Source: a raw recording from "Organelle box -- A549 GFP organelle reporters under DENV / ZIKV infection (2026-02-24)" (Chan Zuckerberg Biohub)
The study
Live A549 human lung adenocarcinoma cells, each well carrying one GFP-tagged organelle marker, were imaged in 3D every 6 hours on a spinning-disk confocal, in two uninfected wells, one Dengue-infected and one Zika-infected well per marker.

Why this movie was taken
It is one field of an uninfected control well (B3), part of a collection for comparing organelles with and without virus; it was not chosen for what it shows. Left: GFP-tagged VPS35, a marker for retromer/endosomes, as a maximum projection that may not span the cells' whole depth, gamma 0.7, brightest parts can saturate. Right: label-free phase, one plane, reconstructed from brightfield. 0.352 µm per pixel. Only 4 frames, at 0, 6, 12 and 18 h after the first; filming began a few hours after virus was added to the infected wells. Cells can move, divide or detach unseen between frames. Contrast is fixed; bleaching, drift and focus are not corrected. Virtual-stain nucleus and membrane channels are not shown.

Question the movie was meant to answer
Without virus, how do the VPS35-GFP signal and the cells' number, shape and arrangement compare across the four time points, as a baseline for infected wells?

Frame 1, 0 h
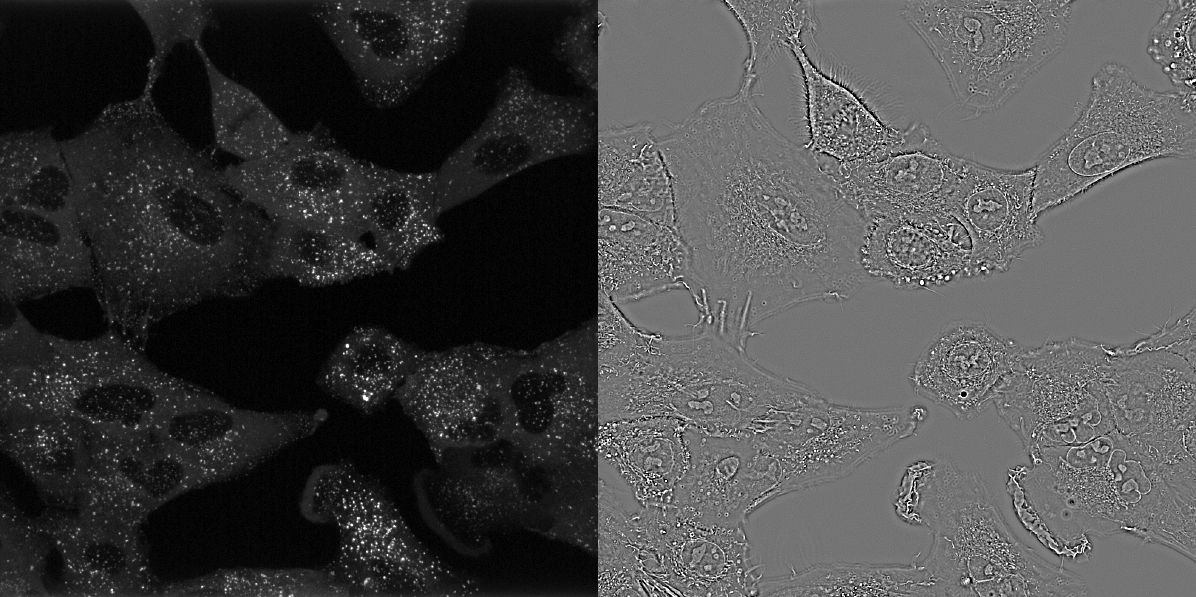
VPS35 is the core subunit of retromer, a coat that in other work gathers receptors and transporters on endosomes and returns them to the Golgi or plasma membrane, sparing them from lysosomal breakdown. Retromer cycles between cytosol and membrane, so VPS35-GFP puncta report endosomes carrying the coat, and the haze between them is mostly the soluble pool. These A549 cells see no virus, so the time course asks how far endosomes, cell number and shape drift through growth and migration alone.

At the start the cells look healthy and subconfluent, spread flat in islands over about 60% of the field. Phase shows interphase nuclei with clear nucleoli, and no cell is obviously in mitosis. Each cell holds many separate puncta in the cytoplasm, while nuclei largely exclude the marker; the few spots over them probably lie above or below in the projection. Some cells scatter their endosomes, but others already gather them: the bright cell at the lower gap packs them on the gap-facing side of its nucleus, and the large flat cell concentrates them to one side of its own. Neighbours differ in haze and spot brightness, probably through uneven expression or cell thickness. A compact cell in the central gap carries a few larger bright spots, perhaps clustered or enlarged endosomes.

Two cells bordering a gap extend thick, ruffled lamellipodia that contain diffuse VPS35 but almost no puncta, as expected where actin-rich edges exclude organelles. Tapered tails and fine fibres elsewhere also suggest motile cells.

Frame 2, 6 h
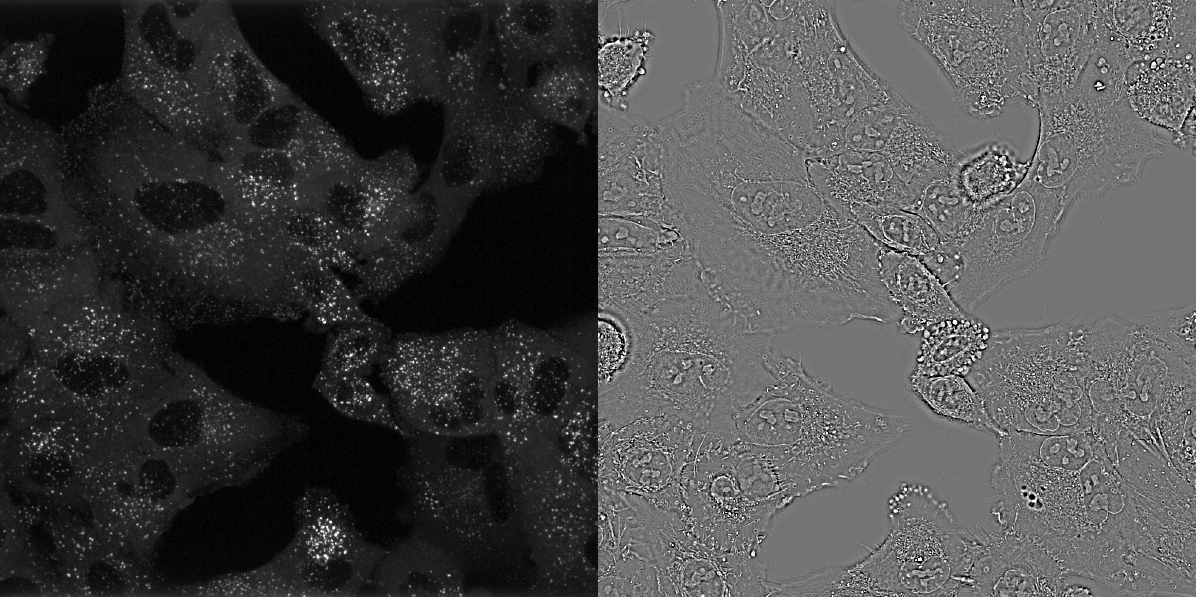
The cells have spread and crowded together, covering about 77% of the field instead of 60%. The small gap between the left-hand islands has closed, and a chain of small cells now splits the central gap in two. Two of them sit where one compact cell sat before, so they could be its daughters, though the division was not seen. By eye, nuclei rise from roughly 23 to 35. That is more than division at about one doubling a day would give in 6 h, so cells probably also migrated into the field. Two rounded cells in phase could be mitotic or detaching; neither shows a distinct VPS35 signal of its own, perhaps because each sits above the projected depth. Two other compact cells near the upper edges do hold dense, bright puncta.

VPS35 stays punctate and cytoplasmic, so retromer still loads onto endosomes. Across the field bright puncta are hardly more clustered than before, so there is no general move toward nuclei. The cell at the lower gap, if it is the same one, keeps its puncta on the gap-facing side of the nucleus, but they now form a tighter cluster, probably through dynein-driven transport toward the centrosome. The large flat cell's looser cluster has shifted to another side of its nucleus, which now looks clearly larger, through flattening or growth. Fine, dim puncta dot this cell's thin margins, so not every cell edge excludes endosomes as the earlier ruffles did. Those ruffles are gone, showing that protrusions turn over within 6 h.

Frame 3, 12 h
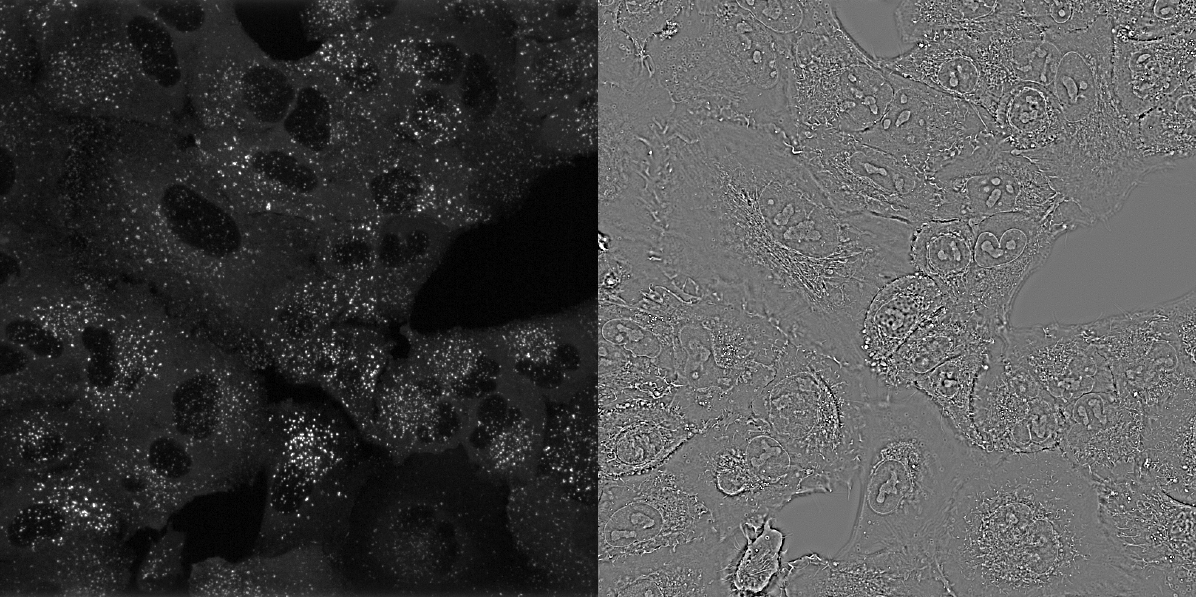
The uninfected culture keeps closing its gaps, now covering about 90% of the field. The small central cells and the large flat cell's lower margin meet neighbouring islands, leaving one wide opening, a smaller lower gap, a remnant at the upper edge and narrow clefts. The cell at the lower gap has moved about 30 µm into that space and flattened, probably by lamellipodial crawling, with its bright endosome cluster still ahead of its nucleus on the side facing the cleft. This is consistent with front-polarised endosome positioning, though one cell can't establish it. The wedge-shaped neighbour has blunted its point, perhaps on meeting other cells.

VPS35 stays punctate, so retromer remains on endosomes, and perinuclear clusters persist beside dispersed patterns. A large, well-spread cell near the lower right has very little VPS35-GFP. It has two nuclei and resembles the dim two-nucleus cell that carried a ruffle at 0 h; if it is the same one, its dimness is lasting, which favours low reporter expression over lost endosomes, with thinning at its edges adding to it.

The rounded cells seen at 6 h are no longer there. Re-spreading after mitosis fits, but detachment is possible. In the lower gap a newly contracted cell, refractile and fringed with fine fibres, still holds VPS35 puncta with only slightly reduced haze. It may be retracting or newly attached, and nothing shows that it is dying.

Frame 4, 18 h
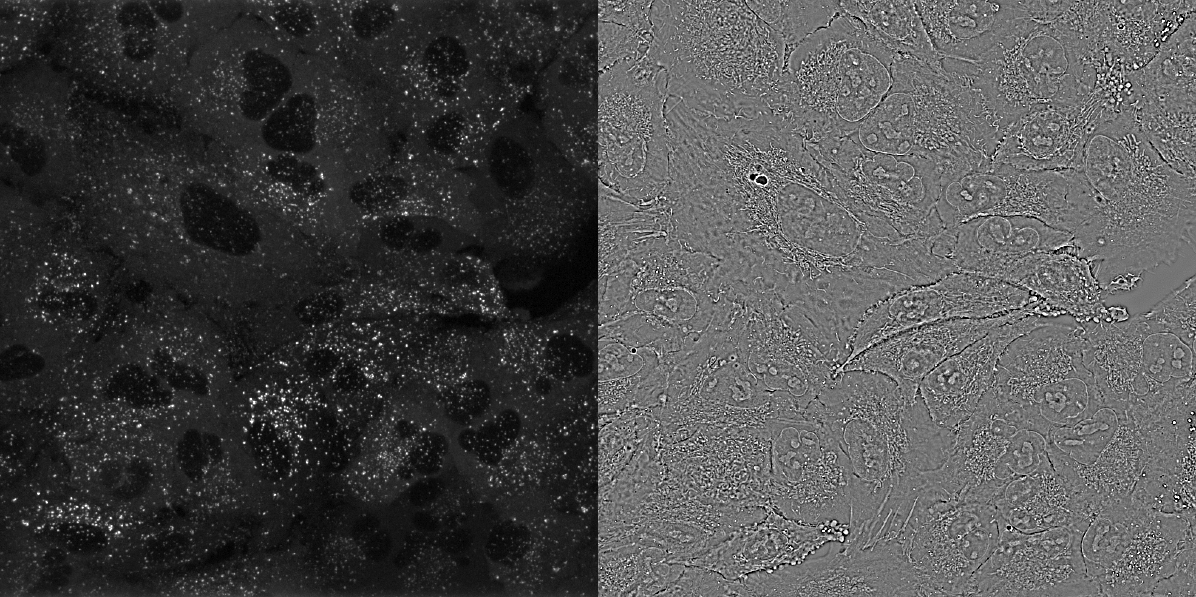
The uninfected culture is now nearly confluent, covering about 98% of the field. Cells have covered the lower gap and most of the large opening, where a thin, weakly labelled cell now spreads along the upper edge. By eye the number of nuclei is about the same as at 12 h, near 40, so this last closure comes mainly from cells already present spreading out rather than from added cells. Two cells at the remaining gap have become narrow and spindle-shaped, with beaded tips in phase that probably mark retracting edges. Where the contracted cell lay, an elongated cell with a nucleus, VPS35 puncta and a blebbed tip is now present; if it is the same cell, it survived and re-spread.

Retromer stays on discrete endosomes and out of nuclei. The brightest cluster remains on the same side of its nucleus, though looser. The adjacent cleft has closed, so an open edge is not needed to hold it there, but the nucleus has also moved on about 15 µm toward that side. Front polarisation and a stable centrosomal position therefore both still fit. Puncta have not dimmed: their density per cell area, their brightness and the haze all match earlier frames. Bright puncta are somewhat more evenly spread over the field than at 6 h. Across 18 h, crowding and cell shape change far more than the VPS35 pattern, a baseline infected wells must be judged against.

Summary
Retromer, reported by VPS35-GFP, cycles between a soluble cytosolic pool and endosome membranes. In other work it rescues receptors and transporters from lysosomal breakdown. Throughout this movie VPS35 forms many discrete cytoplasmic puncta over a faint haze and is largely absent from nuclei, so retromer stays loaded on endosomes.

At 0 h the A549 cells form flat islands separated by gaps, and two cells extend ruffled lamellipodia; some cells scatter their endosomes and others already gather them beside the nucleus. By 6 h the ruffles are gone, the left-hand islands have joined, small cells bridge the central gap and two cells are rounded. By 12 h one wide opening, a smaller lower gap and narrow clefts remain, and the rounded cells are no longer seen. By 18 h the layer is nearly confluent, with one main opening at its edge and spindle-shaped cells beside it. Spreading closes the gaps, probably helped up to 12 h by division and inward migration, though neither is seen directly.

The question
The movie answers most of it for this field. Cell cover rises from about 60% to 77, 90 and 98%. Nuclei counted by eye rise from roughly 23 to 35 and then about 40, with no clear gain from 12 to 18 h. Shapes change from spread cells with ruffles and tails (0 h) to mostly packed cells, plus a few narrow ones (18 h). VPS35 is steady: 70 to 80 puncta per 1,000 µm² of cell at every time, with no fall in haze or punctum brightness by 18 h. Dispersed and perinuclear patterns coexist from the start; bright puncta become somewhat more evenly spread by 18 h. Three other uninfected fields also fill in, with similar puncta densities, though some lose a little brightness after the first frame. The 6 h gaps hide division, death and migration, so infected wells should be compared at matched time and crowding.

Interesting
1. The cell near the lower gap keeps its endosomes on the same side of its nucleus from 0 to 18 h, tightest at 6 h, while its surroundings change. This could reflect a stable centrosomal position or a lasting direction of movement, since the nucleus moves toward that side after 6 h. I am fairly confident of the persistence, less of cell identity. Label the centrosome, image every few minutes and depolymerise microtubules.

2. The ruffles at 0 h contain diffuse VPS35 but almost no puncta, whereas the large flat cell's thin margins hold fine puncta at 6 h. Dense actin may exclude endosomes from active edges. Confidence is moderate, since a projection can miss dim spots. Image actin with VPS35 and block Arp2/3.

3. VPS35-GFP brightness differs strongly between neighbours, most clearly in a dim two-nucleus cell that looks like the same one at 0, 6 and 12 h. Stable low reporter expression is likely; a real retromer difference is possible but unproven. Stain total VPS35 and VPS26, and test cargo recycling in dim and bright cells.

